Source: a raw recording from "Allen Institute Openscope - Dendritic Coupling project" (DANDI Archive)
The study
The collection was made to test predictive-coding ideas by asking whether coupling between apical dendrites and cell bodies of pyramidal neurons depends on how well visual input matches predictions. Mice were habituated to Gabor sequences and natural movies, whose patterns were later violated.

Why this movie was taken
It samples a session with reversed playback. Awake head-fixed female mouse 621603 (Rbp4-Cre;Camk2a-tTA;Ai93, 168 days), free to run on a wheel; primary visual cortex. GCaMP6f in layer 5 pyramidal neurons brightens as calcium rises with activity. Two simultaneous two-photon planes: left, nominal 30 µm, aimed at apical dendrites; right, nominal 350 µm, aimed at cell bodies. Bright cells can ghost at the same spot in the other panel. 160 frames, 0 to 44.41 s, about 0.28 s apart; scale not recorded. Movies: 'Touch of Evil' reversed 0.8-9.8 s; 'worms' reversed then forward 10.8-19.8 s; 'worms' reversed 20.8-29.8 s; 'flower' reversed 30.8-39.8 s; 'worms' forward then reversed from 40.8 s; 1 s blanks between. Running: mainly about 13-29 s and after about 38 s. Motion-corrected and denoised by the authors; each frame averages three raw frames; fixed contrast set separately per panel, gamma 0.7; possibly rotated or mirrored.

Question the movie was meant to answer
How does calcium signal in each plane vary over time, and does it relate to the other plane, movie playback or running?

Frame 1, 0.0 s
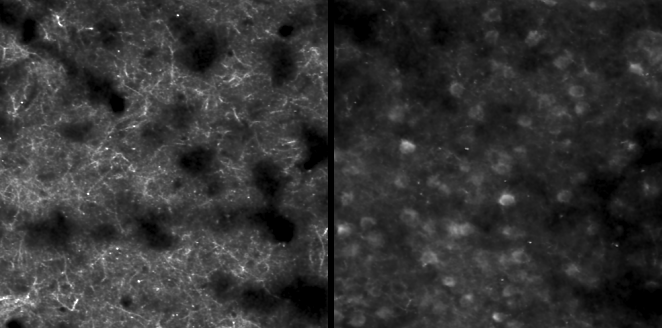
Layer 5 pyramidal neurons of primary visual cortex are filmed at two levels. Their cell bodies lie in the deeper plane, and their apical dendrites climb toward the surface and branch into tufts in layer 1. From other work, basal and perisomatic inputs carry much of the feedforward visual drive, while the tufts receive many feedback and modulatory inputs. Spikes travelling back up the dendrite and calcium spikes near the tuft can couple the two compartments. GCaMP6f reports the resulting calcium, rising quickly but decaying over hundreds of milliseconds, so it blurs individual spikes. The experiment asks whether this coupling shifts when familiar movies are reversed, and running could change the gain independently.

At this moment the first movie has not begun and the mouse is outside its main running periods. The tuft plane is a dense mesh of fine processes from many neurons, interrupted by dark gaps that are probably blood vessels and their shadows. In the deeper plane, most somata are dim rings because the sensor is largely excluded from their nuclei. A few are much brighter, so they may hold raised calcium or simply express more sensor; one frame cannot separate these. Nor can it link any tuft branch to its soma.

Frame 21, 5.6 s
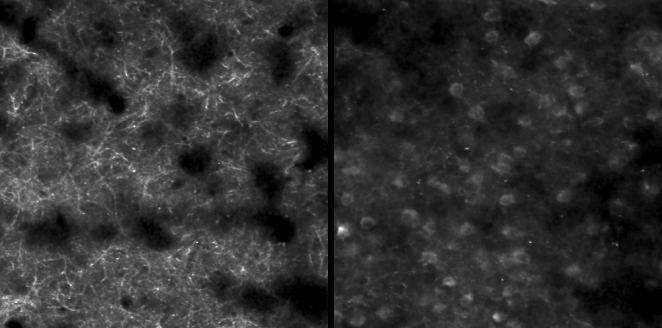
The layer 5 neurons are firing sparsely and in turn, each raising its own calcium while most neighbours stay near baseline. This settles the earlier doubt: the two brightest somata at the start really held raised calcium, because both fade to dim rings by about 2.0 s. The tufts peak at 0.6 s, when several separate branches, one of them forked, light up along their length; the two bright somata strengthen then and a third joins them. The branches are dim by 1.1 s, whereas the somata take about another second to clear. This event was under way by 0.3 s, before playback began at 0.8 s, so it is unlikely to be a response to the reversed film.

A different soma brightens briefly at 2.0 s and again from 2.8 to 3.6 s, so it probably fired twice. During its second rise, at 3.1–3.4 s, the tufts produce another clear event: forked segments beside a vessel and a straight dendrite far from them light up together, while a few other somata rise only moderately. The overlap in both planes fits back-propagating or local dendritic spikes, but no branch can be traced to a soma, and the dim streaks and spots among the somata that match tuft segments are probably ghosts. Both planes are quiet from 4.5 to 5.3 s; by 5.6 s a cell at the edge of the field has begun to brighten.

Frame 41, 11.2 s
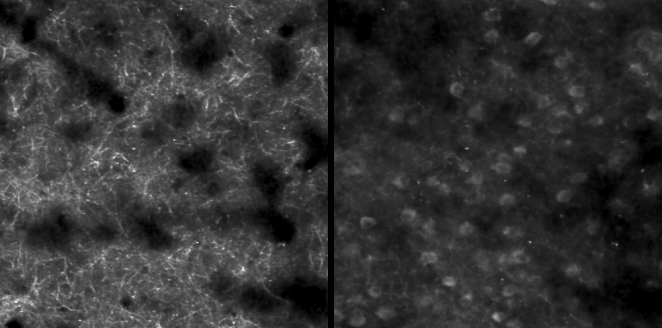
The layer 5 network keeps firing sparsely, and late in the first film it produces a strong tuft event. As the edge soma fades after 6.1 s, one of the somata that led the opening event fires again: it is intense at 6.7–7.0 s and has largely cleared by 7.5 s, with almost no tuft signal here. At 8.4 s a compact body with short processes, perhaps a soma or branching trunk, flares along with a few tuft branches. At 9.2 s neighbouring tuft branches beside a vessel light up along their lengths, probably as one neuron's tuft, while one soma brightens intensely and another modestly.

The branches are back to baseline by 9.8 s, but the brightest soma holds until then and is still fading at 10.3 s. If they belong to one cell, the thin dendrites may clear calcium faster or the soma may have fired longer; dendritic transients of these neurons do rise and decay faster than somatic ones in other work (PMC6974354). They could equally be different cells. The timing fits back-propagating spikes or a dendritic calcium spike. A small spot matched across planes is probably a ghost.

By 11.2 s, shortly after 'worms' begins and before the main running, neither plane shows a population-wide response.

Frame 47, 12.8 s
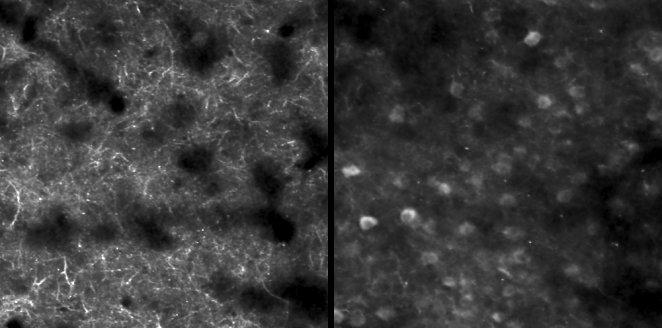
The layer 5 network moves from sparse, one-cell-at-a-time firing to shared activity in both planes, just around the time running begins. Through 11.7 s it stays quiet. One soma then starts to rise at 12.0 s and is intense by 12.3 s, joined by a second, and both stay high at 12.6 s, as expected of short spike bursts. No comparable tuft event accompanies them, so their spikes may invade the tuft weakly, or their tufts may lie outside this field.

By 12.8 s those two are fading while several other somata across the field brighten together. In the same frame separate groups of tuft branches light up along their lengths, so more than one neuron's tuft is probably involved. A thin process in the soma plane and a round spot in a dark tuft-plane gap match bright structures opposite, so they are probably ghosts.

This synchrony suggests a shared drive, perhaps running-related arousal, but a moment in 'worms' could also cause it.

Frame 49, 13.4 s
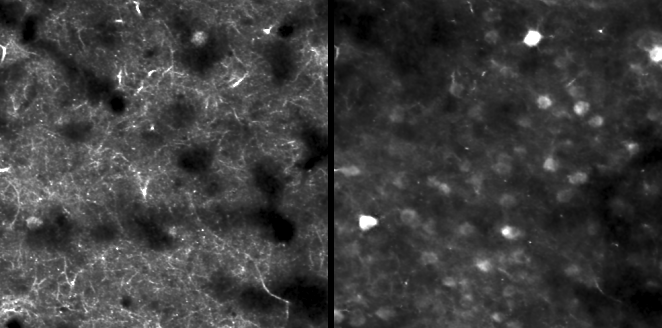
The layer 5 network deepens its shared activity as running begins, but it recruits neurons in succession rather than all at once. Three somata, dim or only partly raised at 12.8 s, become intense by 13.1 s and stay so at 13.4 s, as expected of continued bursting. A fourth is still dim at 13.1 s and intense at 13.4 s. Several other cells, including a loose cluster of neighbours, climb more modestly, some peaking at 13.1 s and others at 13.4 s, while the two somata that opened the episode fade.

The tufts turn over too: lower branches peak at 13.1 s and fade by 13.4 s, upper branches light up at 13.1 s and largely persist, and a forked branch and a long process brighten by 13.4 s. Activity in both planes thus overlaps, consistent with back-propagating spikes or tuft calcium spikes, though no branch can be matched to a soma. Round spots in tuft-plane gaps and thin streaks among the somata match structures opposite, so they are probably ghosts.

Running-related arousal probably raises gain, but staggered, selective recruitment also fits changing content in 'worms'.

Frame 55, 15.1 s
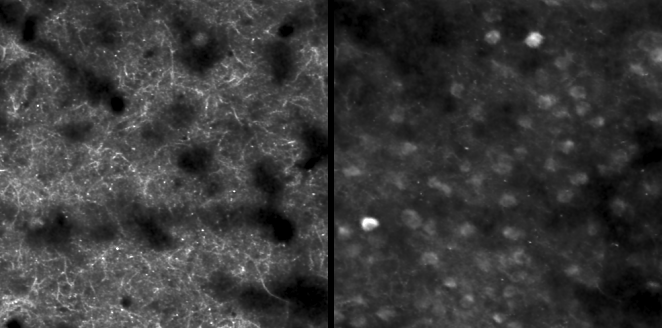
The burst of shared activity subsides, tufts before the most active somata, although running is under way and 'worms' is still playing. One long, thick dendrite dominates the tuft plane: it brightens along its length by 13.7 s, a side branch joins at 14.0 s, and both fade by 14.8 s. This suggests calcium entry across a connected arbor, by back-propagating spikes or a dendritic calcium spike. Other tuft branches flash briefly and separately, and by 15.1 s the mesh is near baseline.

A soma at the field's edge, one of the two that opened this episode, fires again and peaks at 13.7–14.0 s, overlapping the long dendrite, but no continuity links them. Most somata fade, yet two remain bright. One dips at 14.2 s and recovers by 14.5 s, so it probably fires again rather than merely clearing calcium slowly. A neighbour of the other rises at 14.0 s and lingers.

This decline hints that running alone does not sustain the volley, but only weakly: speed is known only as 2.2 s means, so the mouse may have slowed within this stretch. Running onset or a passage of the film remains plausible.

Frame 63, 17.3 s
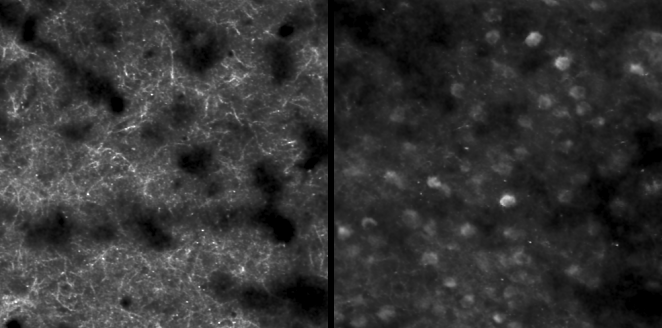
The layer 5 network returns to brief, selective events while 'worms' continues and the mouse runs more slowly, about 4 cm/s on average, and tuft activity again accompanies some somatic bursts. The long-active soma that had dipped and recovered clears most of its calcium, whereas another fades until 15.9 s, rebounds to a peak at 16.8 s and then dims, so it probably fired a second burst.

Two episodes stand out. A soma and its neighbour begin rising at 15.9 s and are intense by 16.2 s, and tuft branches near a vessel follow the same course, faint at 15.9 s and bright at 16.2 s. The branches fade by 16.8 s while the first soma is only beginning to decline. A different soma is intense at 16.8 s and another brightens at 17.0 s, as different tuft branches glow; these branches are near baseline by 17.3 s. One soma outlasts them, and another rises.

The two compartments start within one frame of each other, so their order is unresolved; back-propagating spikes, tuft calcium spikes or both would fit. No continuity is visible, and the tuft's parent soma could lie elsewhere. Faint streaks among the somata are probably ghosts. Selective turnover fits changing film content as well as running-related gain, and the slower running would also fit the smaller events.

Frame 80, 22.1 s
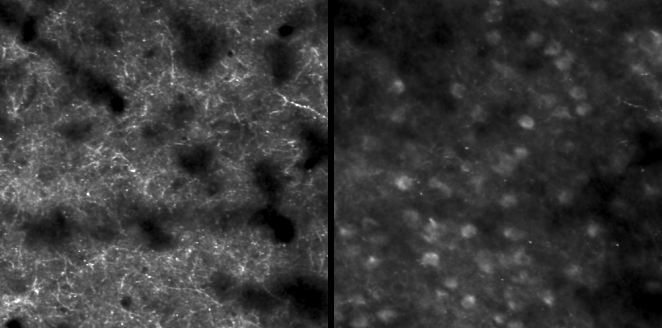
The layer 5 network quietens late in the first 'worms' film while the mouse runs slowly, then resumes selective firing around the blank and next film. The somata and tuft branches active at 17.3 s are near baseline by 18.2 s. A soma at the field's edge is bright from 18.4 to 20.9 s, probably through repeated spiking, and fades by 21.8 s. Another rises by 19.6 s and peaks at 20.1 s, during the blank, so its firing probably continued around film offset. The tufts stay quiet throughout, so strong somatic activity does not require a large tuft event in this field. Softer cell outlines in this stretch suggest a focal shift, which could hide weaker events.

As 'worms' restarts in reverse at 20.8 s, one soma flares at 20.9–21.2 s with a few short tuft segments. The balance then reverses: at 21.5–21.8 s separate short branches and, most strongly at 21.8 s, a long dendrite far from them light up along their lengths, while no visible soma rises more than moderately; the dendrite is already fading at 22.1 s. This suggests branch-wide calcium entry, possibly in cells whose somata lie outside the field. The dendrite's streak among the somata is probably a ghost. Film onset may contribute, but one transition cannot show it.

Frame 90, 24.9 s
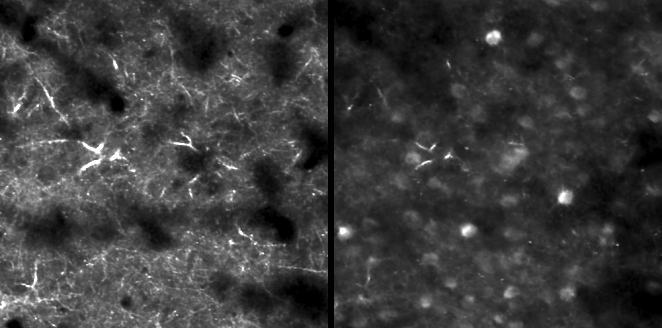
The layer 5 network produces two volleys with different balances between somata and tufts, separated by a lull while running and reversed 'worms' continue. By 22.3 s six to eight scattered somata are bright together, but only one long tuft branch lights up strongly. Most have faded by 23.5 s, when a short tuft process at the field's edge flashes with little somatic counterpart. One soma dims at 23.2 s, surges again at 23.7–24.0 s and once more at 24.6 s, so it probably fires repeated bursts without a sustained tuft signal here.

The second volley starts in the tufts. At 24.6 s a thick, forked dendrite is already bright while three somata are only beginning to rise; by 24.9 s many separate branches light up along their lengths and those somata are intense. This order fits tuft calcium spikes, although somatic transients also rise more slowly than dendritic ones (PMC6974354), and the forked dendrite need not belong to any of these cells. The matching forked streaks among the somata are probably ghosts.

The first volley falls about 1.5 s into the film, as did the onset of the previous 'worms' burst, hinting at content drive, but different somata took part. The second has no such counterpart in the earlier film. Mean speed is about 22 cm/s from 24.4 s, the fastest so far, so running may contribute to it, whereas the lull argues against running alone.

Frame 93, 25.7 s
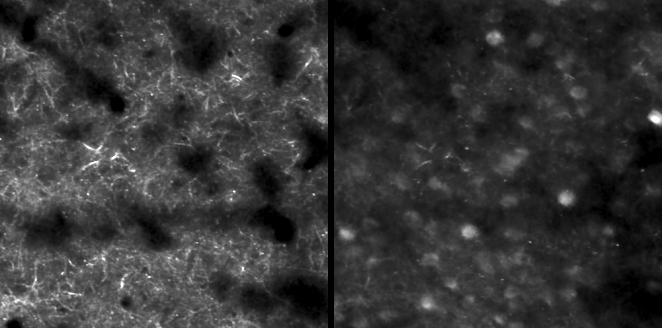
The volley ends as calcium clears from both compartments, while a soma at the field's edge begins a separate burst. The thick forked dendrites and nearby branches are still bright at 25.1 s. Many thinner branches have dimmed by 25.4 s, but the fork lasts longer and is only faint by 25.7 s. Thicker dendrites probably clear calcium more slowly because they have less membrane per volume, though they may also have admitted more. The four intense somata hold until about 25.4 s and then dim, so their spiking has probably stopped or slowed.

The edge soma jumps from dim to bright at 25.1 s and is still intense at 25.7 s. A few other tuft branches brighten at 25.1 s as well, then fade while that soma stays high. This fits brief tuft invasion followed by continued somatic firing, but no branch can be traced to the cell. A lower soma peaks modestly at 25.4 s. Such staggered recruitment and decay, while running and reversed 'worms' continue, again favours cell-specific drive over uniform arousal.

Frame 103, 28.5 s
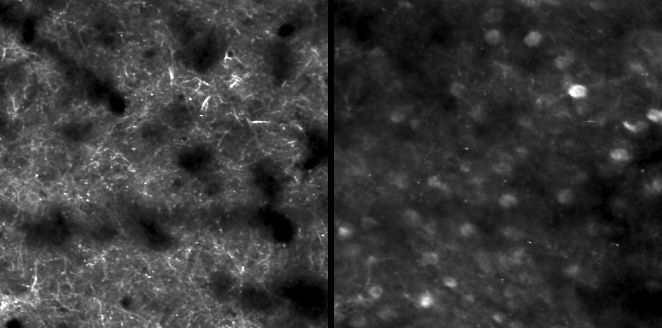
The layer 5 network passes firing from cell to cell for about two seconds with almost no tuft activity, then produces a volley in both compartments. The edge soma and other earlier cells clear their calcium gradually after 26.0 s. A soma with short processes and another below it brighten by 26.3 s; the first peaks at 26.5 s. By 27.1 s the edge soma that fired for so long around 19–20 s is intense again and another is rising to its peak; by 27.7 s one more joins as they fade. The tuft mesh stays near baseline throughout, so these bursts again need no large tuft event within this field.

At 28.2 s a few tuft segments beside a vessel are already well on their way up, when one soma has only begun to rise. By 28.5 s that soma is intense, several cells near the field's edge brighten, including the one active at 25–26 s, and separate tuft branches light up around the vessel and elsewhere. The earlier rise of some branches fits local dendritic calcium entry or simply the faster dendritic signal, and back-propagation remains possible because no branch is matched to a cell. The thin streak among the somata is probably a ghost. Reversed 'worms' continues and the mouse is slowing, so neither is isolated as the trigger.

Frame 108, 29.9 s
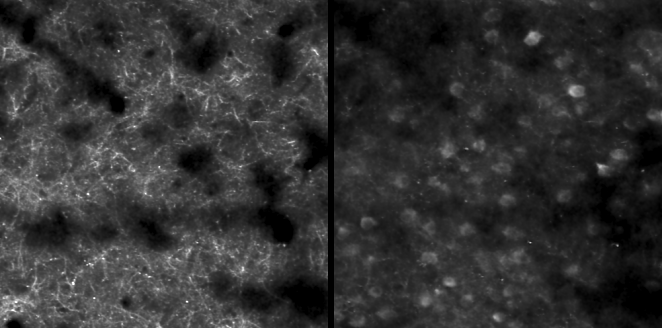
The volley dies down quickly in the tufts and slowly in the somata, then a smaller event re-engages some of the same structures. Most branches around the vessel dim by 28.8–29.0 s, whereas the intense soma holds until 29.0 s and then declines through 29.9 s, so it probably kept spiking after tuft entry ended. A soma above it brightens at 28.8 s and remains raised.

At 29.3 s a horizontal tuft dendrite and a second branch, both active at 28.5 s, light up again, with another at the field's edge. One soma follows the same pattern, bright at 28.5 s, dimmer by 29.0 s and bright again at 29.3 s, making it a candidate parent of one branch. Two coincidences are weak evidence, however, and shared input could explain them. Its neighbour also rises from 29.3 s, peaks at 29.6 s and stays bright longer.

By 29.9 s tuft activity has largely subsided. Recorded speed averages zero from about 28.9 s, almost a second before 'worms' ends, so the 29.3 s event probably did not need running.

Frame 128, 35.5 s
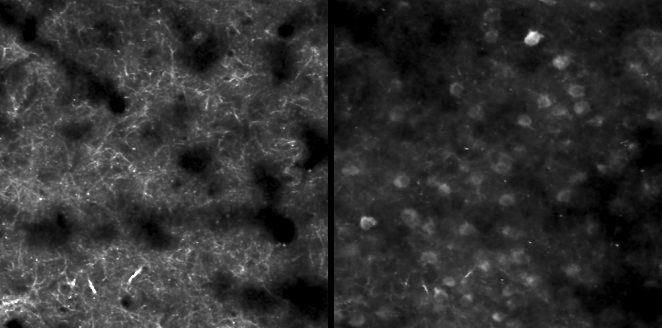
The layer 5 network fires sparsely while the mouse stands still, yet still produces mixed events in both compartments. The soma raised since 28.8 s fades to a low level by 30.4 s, then fires again and peaks at 31.3–31.6 s, while another soma is bright from 30.2 to 30.7 s. Small groups of tuft branches near two edges glow at 30.7 s, just before film onset.

The strongest tuft event comes at 31.0–31.3 s, just after reversed 'flower' starts at 30.8 s: a long dendrite ending in a fork lights up along its length, while several scattered somata brighten. Its extent suggests calcium entry across a connected arbor, by back-propagating spikes or a dendritic calcium spike. Film onset may have triggered it, but one transition cannot show that, and some activity had begun beforehand. It has faded by 31.8 s, and from 32.7 to 33.5 s both planes are near baseline.

One soma is intense at 34.4–34.6 s without a clear tuft counterpart and has largely faded by 35.2 s, when the earlier soma fires again and several others have risen moderately. At 35.5 s two thick, short dendritic segments and nearby thinner branches light up, perhaps through back-propagating spikes or local calcium entry; the matching streaks among the somata are probably ghosts.

The lull fits lower gain without running, but the film changed too, and the events at 31.0 and 35.5 s show that running is not required.

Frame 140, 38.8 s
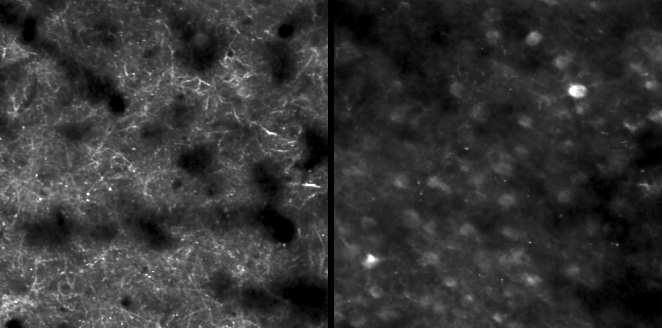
The layer 5 network fires another short volley before running resumes, falls quiet, then re-engages both compartments around the time running restarts. The thick tuft segments lit at 35.5 s are fading by 36.0 s, when a different soma brightens. At 36.3 s one of two adjacent somata and a soma at the far edge become intense, the persistently active upper soma surges again, and many separate tuft branches light up. Half of this tuft signal has gone by 36.6 s and nearly all by 37.1 s, while another soma peaks at 36.9 s, so recruitment stays staggered. Both planes are near baseline at 37.7–38.0 s.

A few tuft segments rise at 38.5 s, when the second of the adjacent pair has only begun to brighten. At 38.8 s that soma is intense, as is a distant one, probably through spike bursts, and the tuft branches are brighter still, on the opposite side from the 35.5 s segments, so different dendrites are probably engaged. Running-related arousal could contribute, but the 36.3 s volley, with the mouse still, did not need it. Softer cell outlines suggest a slight focal shift, which could account for some weaker changes.

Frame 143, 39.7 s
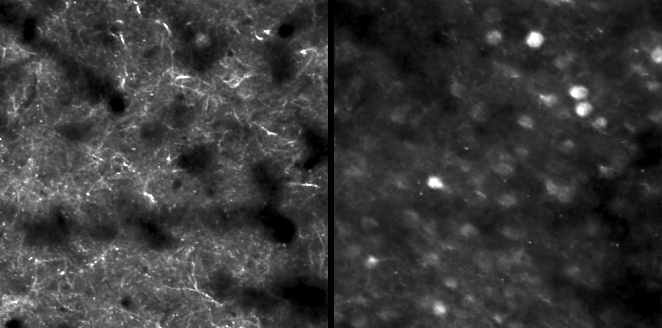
The layer 5 network goes from a few active cells to a broad volley in both compartments soon after running resumes. Until 39.4 s, one soma stays intense, probably by continued spiking, while the distant cell active with it peaks at 39.1 s and then fades. Also at 39.1 s a forked tuft branch and neighbouring segments flash along their lengths, and they have dimmed by 39.4 s while the intense soma has not.

Two other somata begin rising at 39.4 s, when the branches of the coming volley are still near baseline. By 39.7 s both are intense, the long-active cell's neighbour and a soma at the field's edge brighten abruptly, and many separate tuft branches light up along their lengths. The early somatic rise fits back-propagating spikes, with tuft calcium spikes possible, but no branch can be matched to a cell. The thin streaks among the somata and the round spot in a tuft gap are probably ghosts.

The volley falls just before 'flower' ends, so it is unlikely to be an offset response. Running-related arousal may contribute, as around 13 s, but film content remains an alternative.

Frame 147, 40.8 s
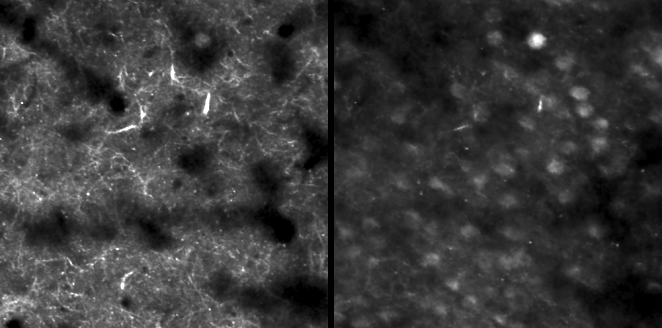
The broad volley clears from most layer 5 neurons during the blank, then a different set of dendrites becomes active before or as the next film starts. Most of the volley's tuft branches are still bright at 39.9 s but dim by 40.2 s. The adjacent pair of somata and the soma near the middle of the field fade more gradually, as expected once bursting stops. One soma stays intense to 40.8 s, so it probably keeps spiking.

A thick tuft segment, faint at 40.2 s, is bright by 40.5 s with a second one far from it; by 40.8 s further thick, forked segments have joined them. Several somata rise only moderately over this time, so the parents may lie outside the field or spike little while local dendritic calcium enters. The sharp streaks among the somata match these segments and are probably ghosts.

The 40.5 s onset precedes 'worms', favouring running-related or internal drive, or a delayed response to 'flower' ending. Movement-related focal shift may exaggerate it.

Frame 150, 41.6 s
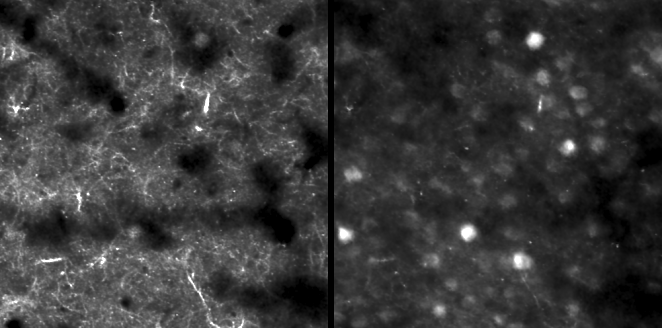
The layer 5 network switches ensembles early in forward 'worms': the earlier dendritic event clears while new somata, then new tuft branches, become active. The lowest thick segment is dim by 41.1 s and the forked ones fade by 41.3 s. One thick segment stays bright throughout, so it probably admitted more calcium or keeps admitting it; thickness alone does not explain the difference.

One central soma brightens briefly at 41.1 s. By 41.3 s three others, including one at the field's edge, are clearly rising, with only short tuft segments active. All three are intense at 41.6 s, when another soma jumps from dim to intense and a long, curved dendrite and several separate short branches light up. The somatic lead again favours back-propagating spikes, possibly with tuft calcium spikes. The thin streak beside the newest soma mirrors the long dendrite, so it is probably a ghost, not proof of continuity.

Running and film onset now coincide; the two earlier 'worms' onsets brought no comparable volley this soon, so onset alone seems insufficient.

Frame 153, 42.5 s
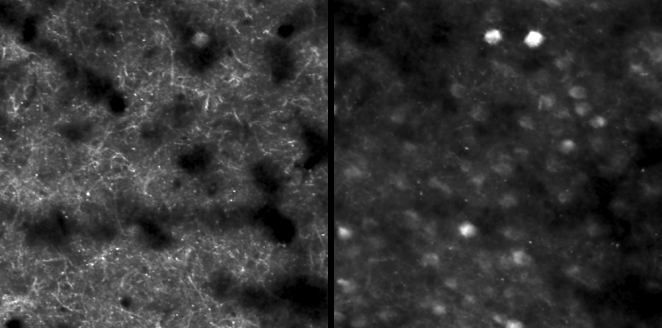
The layer 5 network clears its tuft event within about half a second while firing passes to new somata, so the compartments diverge again. The long, curved dendrite and the persistent thick segment are still bright at 41.9 s but dim sharply by 42.2 s. The segment's calcium entry has therefore probably stopped after more than a second. The soma that jumped up with the long dendrite at 41.6 s also fades by 42.2–42.5 s, which fits a shared brief burst, though their link remains unproven.

The uppermost intense soma stays bright throughout, so it probably keeps spiking, while the edge soma and the central ones decline gradually. Its neighbour, dim at 41.9 s, becomes intense by 42.2 s and climbs further by 42.5 s. Another soma rises modestly, and a cell at the lower edge brightens. No new tuft event accompanies them; the round spot in the tuft gap is probably a ghost. Forward 'worms' and running continue, so this turnover again favours cell-specific drive.

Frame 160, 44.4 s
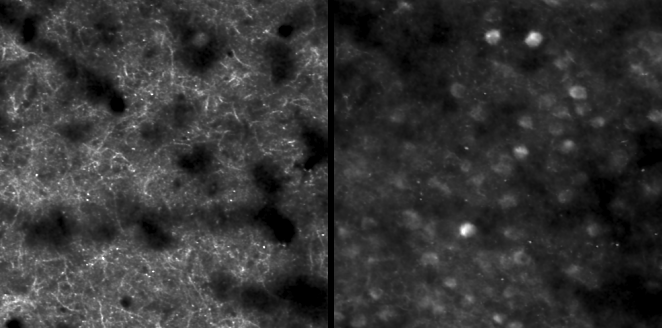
The layer 5 network ends the recording in sparse, staggered somatic firing, with the tufts near baseline apart from scattered short segments. The edge soma, the cell at the lower edge and another in the lower field clear their calcium by 43.6 s. Of the adjacent pair, one declines slowly after 42.7 s, while the other dips at 43.0 s and recovers by 43.9 s. A central soma likewise fades until 43.9 s, then becomes intense again by 44.4 s. Both rebounds probably reflect renewed spiking. A previously dim soma is bright by 43.6 s and peaks near 43.9 s, and another climbs gradually. The spot in the tuft gap dims as the declining soma does, supporting the ghost reading.

Running and 'worms' continue without a new volley, so neither alone seems sufficient. Over the recording, large tuft events usually overlapped somatic activity, whereas many somatic bursts lacked them. This suggests conditional coupling, but untraced branches and single film passes leave its cause unresolved.

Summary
Layer 5 pyramidal neurons carry signals between deep cell bodies and apical tufts near the surface. GCaMP6f showed calcium in both compartments, but no branch could be traced to a soma. Firing was mostly sparse and passed from cell to cell. A mixed event peaked at 0.6 s, around the first film's start, and tuft events followed at 3.1 and 9.2 s. Shared activity built at 12.3–13.7 s, around running onset, then subsided by 15.1 s. Further volleys engaged both compartments at 24.6–25.1, 28.5, 31.0, 36.3, 39.7 and 41.6 s. Between them some somata stayed bright for a second or more, probably through repeated spiking, while the tufts were quiet (19.0–20.4 and 26.3–27.7 s). Less often, tuft branches lit up with only weak visible somata (21.8 and 40.8 s). Both planes were near baseline at 32.7–33.5 s, outside running. By 44.4 s a few somata were active over a nearly quiet tuft mesh. Back-propagating spikes, tuft calcium spikes or both could explain the shared events.

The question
Partly. Both planes vary in brief, selective events and rise and fall together, but asymmetrically: large tuft events usually overlapped somatic activity, whereas many somatic bursts lacked them. Earlier work on traced V1 layer 5 neurons found the same asymmetry, with at least 40% of somatic events lost on the way to the tuft and a coupling that locomotion did not change (PMC6974354). Activity also followed running here: on average about 4.7 somata per frame were active in running bins against 1.6 at rest (correlation with speed about 0.8 over 20 bins), tufts did likewise, and the largest tuft volley fell in the fastest bin. This is one animal over 44 s. The volleys at 31.0 and 36.3 s came at rest, mice that stayed still in two other recordings also showed mixed events, and a second session of this mouse showed a weaker relation, so running is not necessary. Film content remains open: bursts began about 1.5 s into two 'worms' presentations (12.3 and 22.3 s), but in different somata. With single passes and overlapping running, playback effects cannot be isolated. Cell-specific coupling is not answered.

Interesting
First, tuft signals often ended before somatic ones (9.2–9.8, 28.5–29.0 s). Tufts may join only the start of a burst, or dendrites may clear calcium faster, as seen in other work (PMC6974354). The pattern is fairly sure, the cause is not. Sparse labelling with simultaneous soma and tuft imaging, plus voltage recording, would test it.

Second, the order of the compartments varied. Somata rose a frame before the tufts at 39.4 and 41.3 s, but a thick tuft dendrite led at 24.6 s, some branches led at 28.2 s, and most events started within the same frame. Volleys may therefore begin at either end, with low confidence because frames average and cells are unmatched. Faster imaging of traced neurons, with the tuft selectively silenced, could separate back-propagation from tuft-initiated spikes.

Third, one upper soma fired repeatedly both during running (13.1–17.0 and 39.7–44.4 s) and at rest (2.0–3.9, 31.3–32.1 and 35.2–36.9 s), but stayed dim from 18 to 28 s during running. It may be intrinsically burst-prone, with running prolonging its bursts. The recurrence is clear in these frames; its meaning is a guess. Repeating each film in both directions, during rest and running, and modelling that cell's activity would test this.

